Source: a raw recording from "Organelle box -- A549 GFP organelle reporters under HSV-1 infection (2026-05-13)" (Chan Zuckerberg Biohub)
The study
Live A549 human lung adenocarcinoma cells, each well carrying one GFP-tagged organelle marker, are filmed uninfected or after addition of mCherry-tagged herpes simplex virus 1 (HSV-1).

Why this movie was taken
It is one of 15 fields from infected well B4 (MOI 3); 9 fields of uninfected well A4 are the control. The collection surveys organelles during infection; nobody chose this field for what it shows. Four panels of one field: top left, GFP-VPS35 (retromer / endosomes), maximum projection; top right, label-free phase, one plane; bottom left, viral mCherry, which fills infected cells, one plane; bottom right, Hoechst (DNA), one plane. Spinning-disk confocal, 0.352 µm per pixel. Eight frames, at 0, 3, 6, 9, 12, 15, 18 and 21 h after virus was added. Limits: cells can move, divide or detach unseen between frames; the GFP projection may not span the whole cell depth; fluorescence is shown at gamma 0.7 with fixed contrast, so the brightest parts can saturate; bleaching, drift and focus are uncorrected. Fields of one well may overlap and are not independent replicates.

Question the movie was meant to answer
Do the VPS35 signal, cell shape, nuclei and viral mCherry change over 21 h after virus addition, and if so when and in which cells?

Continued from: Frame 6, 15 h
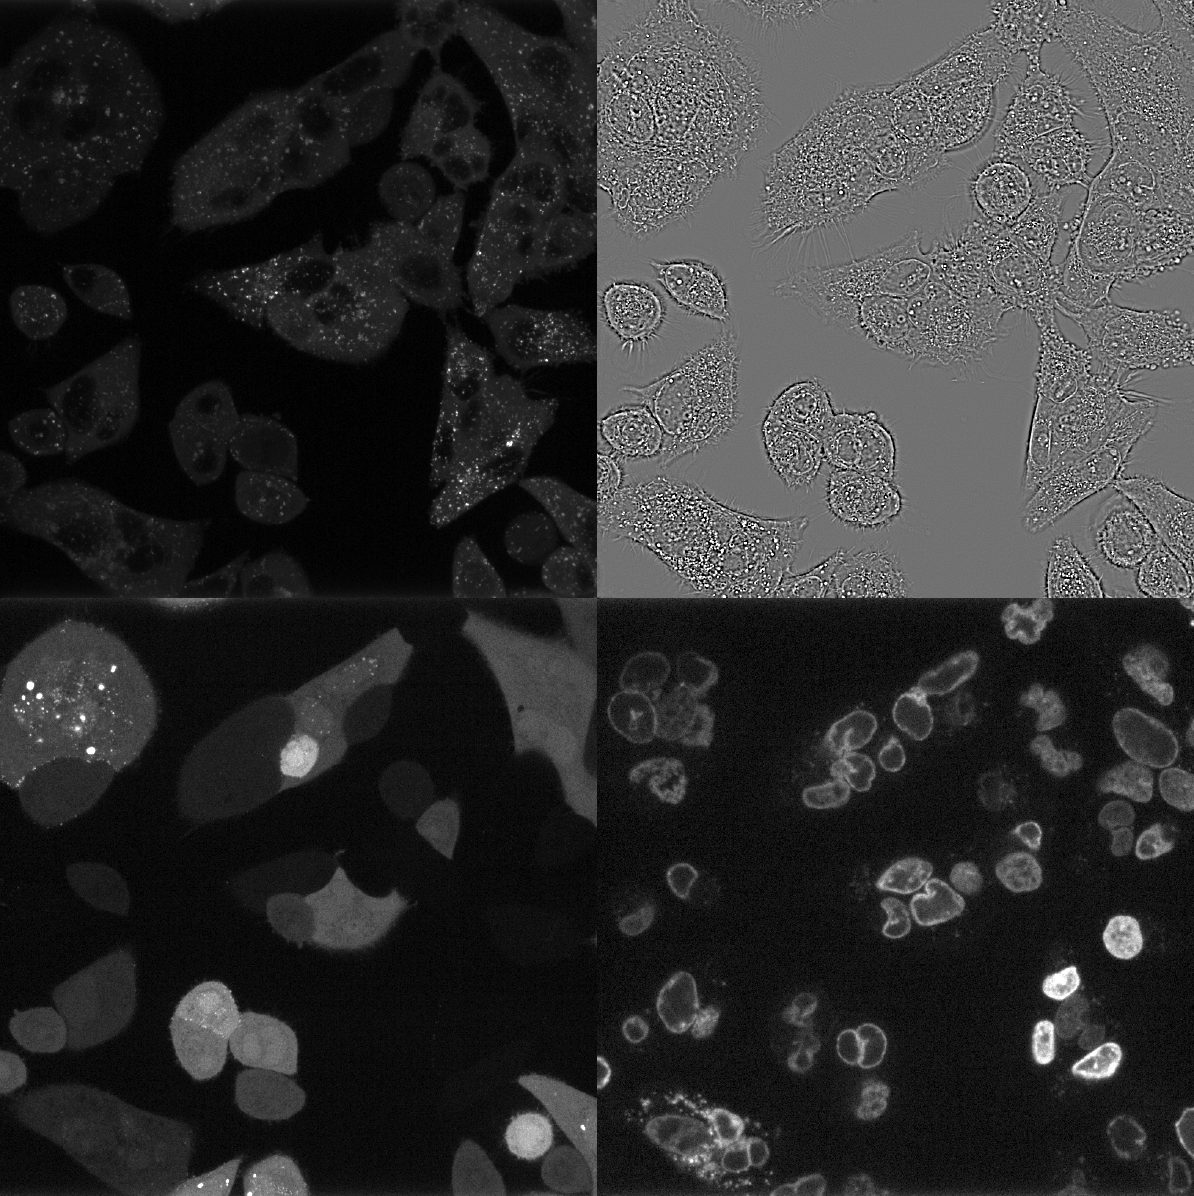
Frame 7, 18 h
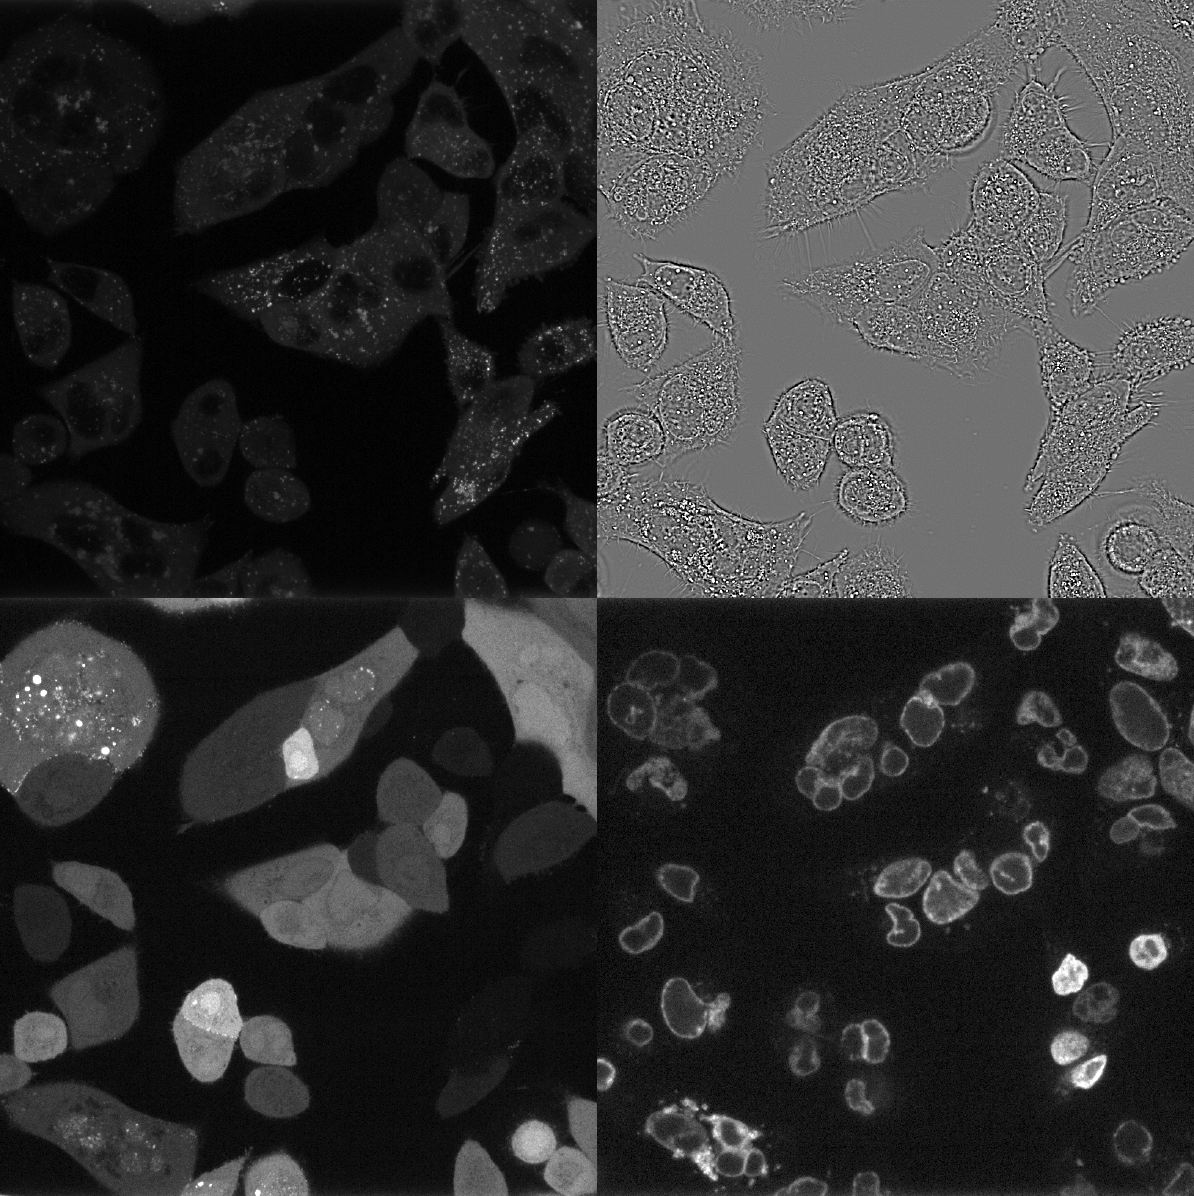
Viral expression now reaches almost every cell, while assembly or aggregation of viral protein is probably advancing in those infected longest. The left tip of the central island has brightened about tenfold. The last mCherry-negative rounded cell on the left is now clearly positive, although it has also elongated, so its rounding was not a fixed state.

The perinuclear mCherry foci seen earlier in the upper-left mass and upper arm have multiplied, and the lower-left syncytium has now developed them too. In other work HSV-1 delivers progeny to junctions for cell-to-cell spread (PMC8704881), which might explain the puncta along contacts, but they could be protein aggregates. Diffuse mCherry steps across such contacts show that many neighbours remain unfused, while nuclei gathering tightly in the arm's lower body support fusion there.

The lower-right island is contracting and splitting. Its weakly positive right-hand cell, faint since 9 h, now has a partly hollowed nucleus, so a low reporter signal came first. Its lowest cell is brighter than the neighbour above, separated by a sharp step.

VPS35 has become coarser: clumps sit between the nuclei of the upper-left mass and in the arm's lower body. Puncta persist in the brightened central tip and form a dense cluster in the positive lowest cell, so retromer loss is not uniform.

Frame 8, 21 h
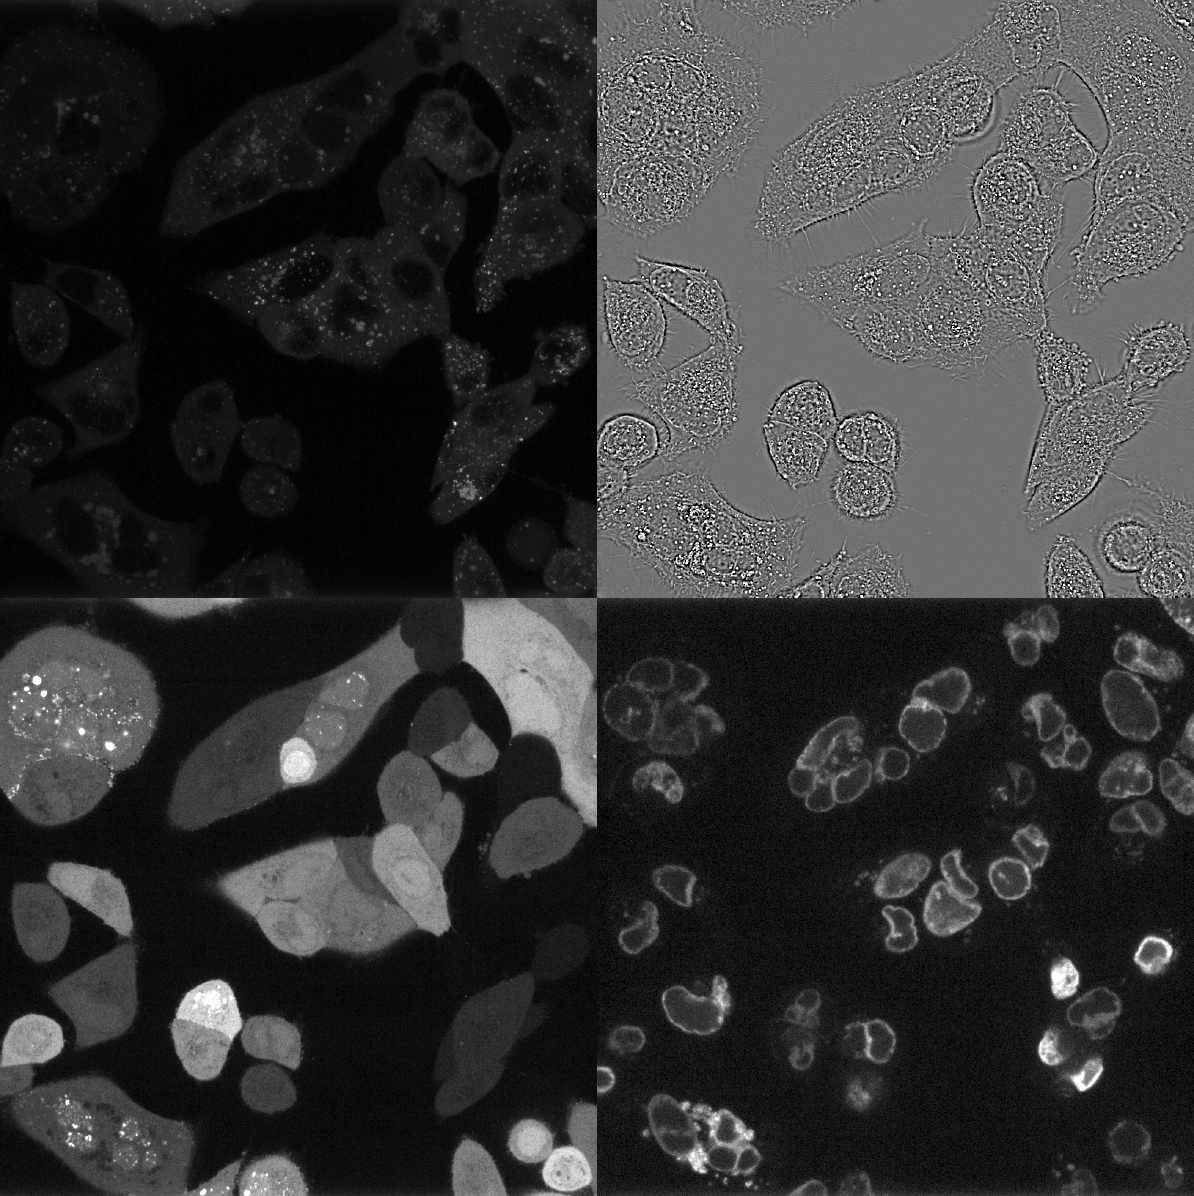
Late viral expression is still rising, and most of the last uninfected-looking cells are joining the course others followed hours ago. In the lower-right island, the cell whose nucleus partly hollowed at 18 h has rounded; its chromatin is now a thin rim and its long-faint mCherry is plainer. The island's upper left cell remains at or near background with a filled nucleus.

Fusion may still be occurring. At 18 h the island's lowest cell was about twofold brighter than its neighbour, across a sharp edge; now mCherry is even through both and the step is gone. Merging of their cytoplasm is the likeliest reading, though rising expression could have matched them by chance. The lowest part keeps its dense VPS35 cluster, while the body above has few bright puncta and a newly hollow nucleus.

Expression can also surge: mCherry more than tripled in the right-hand cell of the central island and rose about tenfold in one of the small pair above. Its sharp edge against its partner shows that these neighbours remain membrane-separated.

In the lower-left syncytium, mCherry foci have multiplied over and around the nuclei, and coarse VPS35 clumps lie among them, probably assembly sites, altered endosomes or aggregates. Most cells remain attached, with no widespread lysis by 21 h.

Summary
Retromer sorts cargo on endosomes while HSV-1 reprogrammes the nucleus, the adhesions and probably the membranes around it. At 0–3 h the A549 cells were spread and mCherry-negative, with one cell leaving mitosis, but bright VPS35 puncta had already fallen by about a fifth at 3 h. By 6 h the small isolated island had rounded up, with mCherry only just detectable in it. At 9 h mCherry was clear in these cells, and some nuclei were hollow with rim-bound chromatin, as growing replication compartments produce in other work (PMC6832731). mCherry-positive cell area rose from about a fifth at 9 h to half at 12 h, three-quarters at 15 h and nearly all by 18–21 h. Islands split, some neighbours apparently fused, and mCherry foci built up around nuclei and along some contacts from 9–12 h. VPS35 puncta and cytosolic haze dimmed together, and the remaining structures became coarser. Onset ranged from 6 h to 18 h or later. In Vero cells at MOI 5, mCherry onset also varied by more than 3 h (PMC5671993). At MOI 3, random particle delivery should miss about 5% of cells, so the latest positives may reflect slow infection or secondary spread. Most cells were still attached at 21 h.

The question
Largely answered for this well. Cell shape changes first in the isolated island and left-hand cells (6 h), later in the large island (9–15 h) and lower-right island (18–21 h). Cell-covered area roughly halves, whereas it grows in three uninfected fields. mCherry is faint at 6 h, clear from 9 h and nearly universal by 18–21 h. Nuclei hollow from 9 h, widely by 15–21 h; the lower-right cell that hollowed at 18 h had carried weak mCherry since 9 h, so no case shows remodelling before the reporter. VPS35 signal within cells falls by about 55%, against 20–25% in uninfected fields, which also keep their puncta and their cover. Two other infected fields repeat this, so bleaching cannot explain most of the loss. It begins before mCherry is visible and is uneven: some positive cells keep dense clusters. With one well per condition, virus is the probable cause but a well effect is not excluded, and lost signal cannot be separated into less protein, degradation or altered depth.

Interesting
1. Fusion looks selective and continues late. The upper-left, lower-left and upper-arm bodies gather nuclei within shared mCherry, and a step between two lower-right cells disappears between 18 and 21 h, while sharp steps persist between other infected neighbours. Clustered nuclei alone are weak evidence, because uninfected fields also contain multinucleate-looking groups. Contact age or glycoprotein level may decide which cells fuse. Confidence is moderate; a membrane dye, mixed-colour cells and faster imaging would test it.

2. Intensely Hoechst-stained cells in the lower-right island progressed slowly: one was weakly positive at 9 h yet hollowed only at 18 h. High DNA content or dye load might slow infection, but strongly stained cells at the lower left were positive by 12 h, so island position is at least as likely. Confidence is low; compare Hoechst at 0 h with mCherry onset in tracked cells across fields, and repeat without dye.

3. Two cells at the lower left and bottom edge held cytoplasmic Hoechst puncta from 0 h, before any viral expression, and sparser puncta occur in uninfected fields, so these deposits did not arise from infection. By 21 h the lower-left syncytium has Hoechst deposits, mCherry foci and coarse VPS35 clumps in the same perinuclear region. Dye-loaded lysosomes gathering beside assembly sites or trapped viral protein could explain this. The regional overlap is fairly clear, its meaning is not; LAMP1 and capsid staining, with electron microscopy, would separate them.

